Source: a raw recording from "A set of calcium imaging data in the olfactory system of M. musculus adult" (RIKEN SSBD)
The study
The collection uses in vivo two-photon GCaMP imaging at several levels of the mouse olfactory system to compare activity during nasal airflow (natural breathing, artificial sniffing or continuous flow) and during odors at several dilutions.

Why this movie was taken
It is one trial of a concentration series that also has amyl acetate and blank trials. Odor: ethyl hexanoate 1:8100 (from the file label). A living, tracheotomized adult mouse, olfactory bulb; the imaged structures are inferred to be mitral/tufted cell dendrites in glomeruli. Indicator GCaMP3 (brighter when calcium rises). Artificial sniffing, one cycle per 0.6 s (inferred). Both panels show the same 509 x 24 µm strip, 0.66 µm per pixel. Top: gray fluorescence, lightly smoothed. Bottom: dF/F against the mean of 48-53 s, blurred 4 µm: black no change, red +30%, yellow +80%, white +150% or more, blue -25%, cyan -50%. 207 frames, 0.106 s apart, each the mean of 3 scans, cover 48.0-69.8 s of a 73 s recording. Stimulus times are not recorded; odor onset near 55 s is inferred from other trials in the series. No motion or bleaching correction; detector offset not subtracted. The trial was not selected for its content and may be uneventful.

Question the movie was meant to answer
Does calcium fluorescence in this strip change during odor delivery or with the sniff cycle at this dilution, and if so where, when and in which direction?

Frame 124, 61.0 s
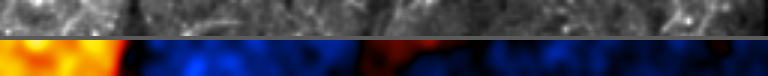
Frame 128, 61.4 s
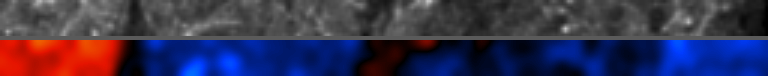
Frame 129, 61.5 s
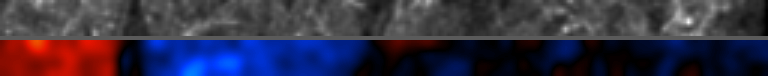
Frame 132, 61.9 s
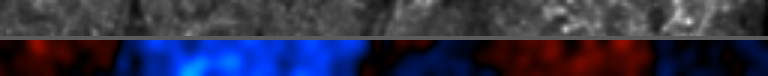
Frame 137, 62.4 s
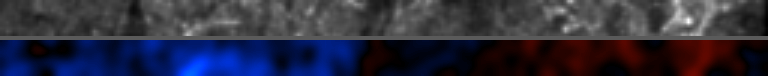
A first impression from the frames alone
A weakly sniff-driven glomerulus gives a positive off-response while its neighbours do not. Seen: this territory swings only about 3% before odor and sits about 5-8% low with almost no ripple during it. Between 61.5 and 61.9 s it climbs to about +10% and is still mildly positive at 62.3-62.4 s. At 61.9 s it is positive, with a sharp edge against the territory past the last gap, while the broad territory is at its lowest. The excursion is larger and longer than its normal sniff ripple. Inference: rebound after inhibition, or receptor axons silenced by the odor that fire again on its removal. Adjacent glomeruli would then carry odor offset with opposite signs.

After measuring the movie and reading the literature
Odor-suppressed glomerulus overshoots for one sniff at offset
In one trial, one patch of a mouse's smell center that a fruity odor had slightly quietened jumped above its resting level for about one sniff when the odor apparently ended; this fits the rebound after odor inhibition already reported by others, but its cause was not tested.

This report rests on one event in one trial. Repeats at this dilution, a stimulus log, receptor-axon calcium and a calcium-insensitive reference are missing, so cause is untested.

Seen: the target territory (T) is a weakly sniffing glomerular patch, -5.4 to +4.4% before odor. Ethyl hexanoate 1:8100 lowers it to about -6% and cuts its sniff ripple from 2.7 to 1.1, while the leftmost territory (L) is strongly driven. As L falls at 61.4 s, T climbs from -7.2 to +10.5% in three frames and is below zero by 62.6 s: one sniff of overshoot (+6.1), a residue (+1.5), then nothing. No step this large occurs in 396 overlapping quiet windows from five movies (maximum 4.1). Shifts stay within 0.3 pixel.

Measurements against: the height is ordinary. A slow hump in the blank reaches 11.3% in a frame and 6.8% per cycle; after detrending the overshoot is 7.3 against 6.4. Speed and timing carry the case. The strict pattern repeated in 0 of 4 other movies, of which 2 could have shown it.

Neighbors: R rises on the same sniff, but its peaks (6.3, 11.4) stay within its usual 7.8-13.6 or below, so it recovers without overshooting; M stays near zero. The sharp edge at 61.9 s is largely R's ripple near its trough. B, not adjacent, sinks to -24%, but B also dips this abruptly before odor in the amyl acetate trial (-11.3 against -11.7), so its offset dip is weaker evidence for opposite coding.

Other doses: T is suppressed at onset in 3 of 3 ethyl hexanoate trials, but at 1:300 and 1:100 it climbs from about 57.5 s, during odor, to near +28 and +20. T and L levels run opposite in 3 of 3 (r -0.76, -0.99, -0.97; blank -0.09), though cycle-to-cycle changes agree strongly only at 1:8100 (-0.82; others -0.46, -0.40).

Inferred: release from suppression with rebound, about 50%; excitation uncovered at offset, 27%; recovery plus chance, 14%. Suppression inherited from quieter receptor axons is plausible from glutamate imaging but not tested here.

Known: PMC3578271 reports inhibited cells resuming at offset, 4 of 7 rebounding, and OFF and inhibited glomerular regions; PMC8127944 cites rebound in tufted cells. The source paper could not be opened. What remains new is a one-trial example resolved to a single artificial sniff.

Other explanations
1) Slow, weak ethyl hexanoate excitation of T, hidden by inhibition and uncovered at offset (27%). For: at 1:300 and 1:100 (2 of 2) T starts low then climbs from about 57.5 s while odor is on. Against: at 1:8100 T is flat near -6 for 6 s.
2) Recovery to baseline plus a chance upward fluctuation (14%). For: blank hump of equal height, 1 of 1 blank. Against: 0 of 396 overlapping quiet windows has such a step, and it coincides with L's fall.
3) Airflow or sniff change when the odor valve switches (7%). For: T and R rise on the same sniff; a study of awake mice found apparent offset responses from sniff bursts. Against: artificial sniffing; R and M do not exceed normal sniff peaks, L falls and B is low. Whether the blank switched a valve is unknown.
4) Axial movement, scatter or display artefact (2%). Against: shifts at most 0.3 px, texture kept, territory-bounded opposite signs. Not formally excluded without a reference channel. Averaging 3 scans (0.106 s) and a 4 µm blur can lower or smear a transient but cannot create a 158-px-wide change over several frames. The 48-53 s baseline fixes where zero lies; detrending leaves the overshoot (7.3). The excerpt includes 8 s after offset.

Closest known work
Nearest opened: PMC3578271, mouse two-photon calcium-dye imaging of juxtaglomerular cells and glomeruli. Inhibited cells resume firing at offset and 4 of 7 rebound above prestimulus rate, variably; of 91 responding glomerular regions 2% were OFF and 11% inhibited. Same: suppression, fast release, rebound. Differs: dye not confined to mitral/tufted cells; rebound shown as cell spiking. Left as new: only that a mitral/tufted glomerular signal shows it within one artificial sniff, n=1.
PMC8127944 (opened): mouse glomerular imaging; includes 1 s after the plume because inhibition induces rebound in tufted cells, citing Cavarretta 2018; rebound not analyzed separately in the passages read.
PMC5955882 (Cavarretta 2018, a model; not opened).
PMC8059884 (opened): suppressed mitral/tufted calcium nearly always comes with suppressed glutamate; bears on mechanism.
PMC3610170 (opened): GCaMP2 glomeruli; apparent offset responses from sniff bursts in awake mice.
PMC6597857, PMC7335155, PMC11908152 (opened): no offset rebound in the passages searched.

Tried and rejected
Motion: at most 0.3 px, correlation at least 0.947 at the event. Display artefact: both panels agree in sign. One bright profile driving the mean: all three sub-parts rise. Baseline drift: overshoot survives detrending, but only just above the blank. Neighbor overshoot: R and M do not exceed normal peaks. Sniff phase across trials: not usable, absolute phase differs. Overshoot scaling: not testable. PMC8275716: no match for the offset terms.

